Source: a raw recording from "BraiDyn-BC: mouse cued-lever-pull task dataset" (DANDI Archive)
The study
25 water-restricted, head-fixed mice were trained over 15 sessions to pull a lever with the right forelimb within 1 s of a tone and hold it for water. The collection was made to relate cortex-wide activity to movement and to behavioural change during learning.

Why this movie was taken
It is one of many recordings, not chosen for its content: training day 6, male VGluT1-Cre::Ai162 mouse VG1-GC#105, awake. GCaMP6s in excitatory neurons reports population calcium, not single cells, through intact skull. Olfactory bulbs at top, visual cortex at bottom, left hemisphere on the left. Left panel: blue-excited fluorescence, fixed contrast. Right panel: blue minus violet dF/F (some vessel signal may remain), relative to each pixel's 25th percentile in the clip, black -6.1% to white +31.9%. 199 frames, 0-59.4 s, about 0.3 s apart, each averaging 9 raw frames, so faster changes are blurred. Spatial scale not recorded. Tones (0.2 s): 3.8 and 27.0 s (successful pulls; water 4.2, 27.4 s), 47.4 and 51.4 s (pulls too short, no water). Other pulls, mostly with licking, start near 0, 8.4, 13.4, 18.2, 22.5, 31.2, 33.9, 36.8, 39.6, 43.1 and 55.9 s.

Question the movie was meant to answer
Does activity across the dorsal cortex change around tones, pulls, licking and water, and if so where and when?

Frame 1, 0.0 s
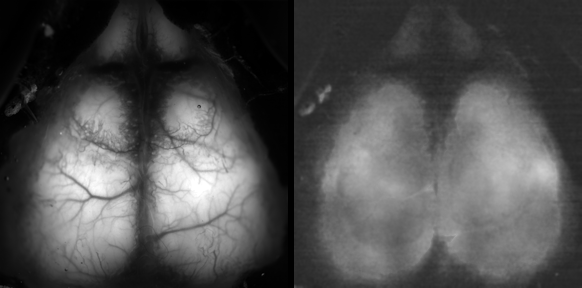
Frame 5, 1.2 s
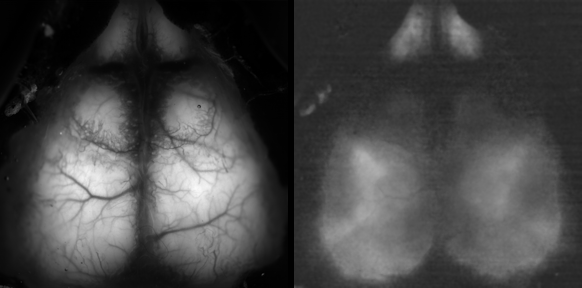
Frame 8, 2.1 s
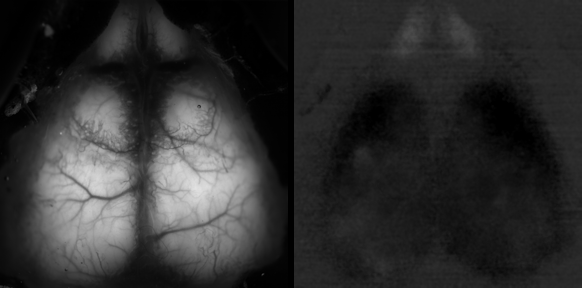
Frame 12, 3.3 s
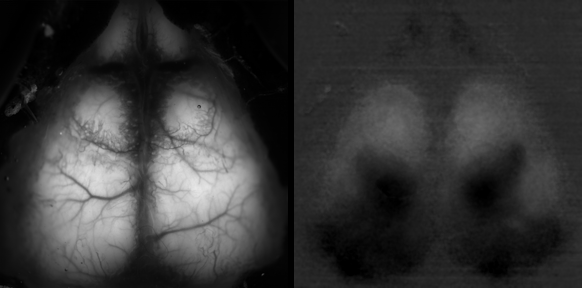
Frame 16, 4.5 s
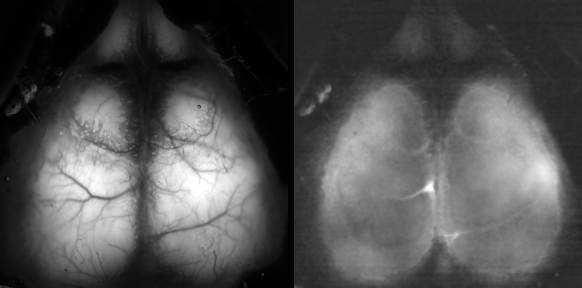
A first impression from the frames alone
The pull cycle is nearly rhythmic, and cued pulls fall close to the running beat. Taking the listed pulls, and placing the cued ones at their tone or recorded pull time, the 15 starts are about 2.7-5.0 s apart (mean about 4.0 s, spread under 1 s). Neighbouring intervals resemble each other: about 4-5 s early, about 3 s from 31 to 40 s, then about 4-5 s again. The kymograph shows the same spaced bands. The 27.0 s cued pull comes about 4.5 s after the previous pull, like uncued neighbours. Frontal cortex was already active before the 27.0 and 47.4 s tones, and the 47.6 s pull follows its tone by only 0.2 s. On day 6 the mouse may be running a self-paced pull-lick cycle, with tones catching it at a late phase. All four tones were followed by a pull within about 1 s, so either the tone also has influence or tone delivery depends on a pull-free delay; one clip cannot separate these.

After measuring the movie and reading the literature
Mouse pulls lever about every four seconds
For this minute a thirsty mouse pulled its lever roughly every four seconds, mostly without a cue; each pull came with a cortex-wide calcium wave, and the cue tones fell late in that cycle because the task delays the tone after every uncued pull.

The tests that would settle this, session-long pull intervals and whether tones reset them, need logs that were not available. What follows rests on one minute, with five other clips as checks.

A thirsty mouse is meant to pull when a tone sounds. In this minute it mostly does not wait: of 14 bouts whose cue status is known, 10 have no tone. The 15 bouts start every 3.99 s (SD 0.76), tighter than refractory-plus-random pulling (p 0.001-0.02), and neighbouring intervals resemble each other (r 0.64, p 0.004). Splitting bouts at 0.3 s weakens this, and uncued intervals alone are borderline (p 0.02, 0.14). All 15 bouts carry a limb-cortex wave. The observation is confirmed as a drifting pace rather than a clock.

The reader suggested tones catch a self-paced cycle at a late phase. They do, 4 of 4, but the paper shows why: a pull during the 3-4 s interval adds another 3-4 s. In all clips 24 of 24 tones came at least 3.2 s after the last visible pull ended. The alignment is made by the task and is no evidence of entrainment.

Whether the tone also acts cannot be decided in this clip: three of four pulls came within 0.4 s, which chance gives at p 0.06-0.24, though three within 0.2 s is rarer (p 0.001-0.03). Across clips 12 of 13 prompt pulls came within 0.4 s; omitting mouse 127, 10 of 11 (p about 0.001). Yet 14 of 27 tones drew no pull within 1 s, so the tone is at best a conditional trigger.

Frontal cortex had risen before 4 of 4 tones, but 43% of random moments show a similar rise, and only 1 of 6 tones in three other clips do. This is weak evidence of preparation. A fixed-delay frontal rise after the previous pull was not significant and reversed in three of four movies.

The pace recurs in part in three of five other clips, none passing every test, and is absent in two; the same mouse ignored eight successive tones on day 10.

Averaging and display cannot produce spacing that is also in the lever log; choosing one minute can exaggerate it. Mice making uncued pulls under wide-field imaging already showed 3 s pacing and pull-driven oscillations (PMC9671502). What remains is a caution: where this rule applies, cue times depend on recent pulls, so pre-cue cortical state should be compared at matched time since the last pull. The cause of the pace, learned timing or simple recovery, is untested.

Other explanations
Tones only coincide with an independent rhythm: against, pooled latency clustering; for, the main clip's own latencies to 0.4 s do not reject it and frontal activity was already up before 4 of 4 tones. About 30%, complement of the tone acting. 
Tone alone drives behaviour: against, 10 of 14 known bouts uncued. <1%. 
Refractory time after pulling and licking, no timing: a 2.4 s refractory is rejected only at p 0.02 (0.14 on uncued intervals). About 40% as source of the pace. 
Slow cortical oscillation gates pulls: bands match pulls 15 of 15, which movement explains; in 105 day 10, 8 of 11 limb-cortex upstrokes lacked a pull, so waves do not need pulls. About 15%, cause untested. 
Imaging artefact: projection is not used (single wide-field view). Averaging nine raw frames blurs order below 0.3 s but cannot create 4 s spacing, which is also in the lever log. The per-pixel baseline shifts levels, not timing. Blood flow: frontal signal agrees uncorrected (r 0.97) and across hemispheres (r 0.99), though the uncorrected signal alone does not exclude vessel effects. Excerpting is the real weakness: a one-minute clip may have caught an unusually regular stretch.

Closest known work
Nearest: PMC9671502 (opened in passages; eLife 2022), wide-field calcium imaging of self-initiated lever pulls. Same: four of six mice learned a 3 s lockout, with inter-pull intervals peaking at 3 s; pulls fall at narrow phases of slow cortical oscillation; the authors say oscillations are likely enforced by repetitive pulls. Differs: no cue. Left as new: only that such pacing appears within a cued task whose tone is reset by pulls, in one clip. 
PMC12307678 (opened): same data, gives the rule; rhythm not found in what I read. 
PMC12370711 (opened in passages): cued bimanual lever task with a 2.5-3.5 s delay added for uncued pulls. 
PMC13738511 / PMC13746218 (opened, abstract only): cortical rotation phase at a 'randomly timed' cue predicts a pull in mice; dataset and cue rule not visible. 
PMC9075950 (opened in passages): internally timed periodic lick bouts, cerebellar ramping. 
PMC7498735 (opened in passages): tone-cued pulls; no uncued rhythm in what I read.

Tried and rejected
Phase reset: post-cued intervals 4.4, 4.1, 4.6, 3.7 s overlap the others (2.7-5.0 s), n = 4. Hazard at matched elapsed time: 2-5 survivors. Body stillness before tones: dropped as a claim; 2 s load bins are too coarse and mixed (0.1, 0.1, 0.2, 0.2, but 0.6 at 44-46 s and 0.7 at 26-28 s, which includes the pull). Frontal-limb lead: limb onset mostly undetected before the pull. Frontal level cued against uncued (5.6-12.5; -5.1 to 13.2) is confounded by the longer waits that tones require. Limb upstroke match in other movies: 12/16, 12/14, 10/14 bouts, and 3/7 in 105 day 10 (p 0.13). Autocorrelation peaks elsewhere inconsistent. The first pooled latency null in a check was invalid (no value for 127) and was redone in a check. Session-wide uncued pulling from trial counts (98 trials, one per 18.4 s): weak, because 105 day 10 has 110 trials yet its clip shows a tone about every 4.5 s with almost no pulls.

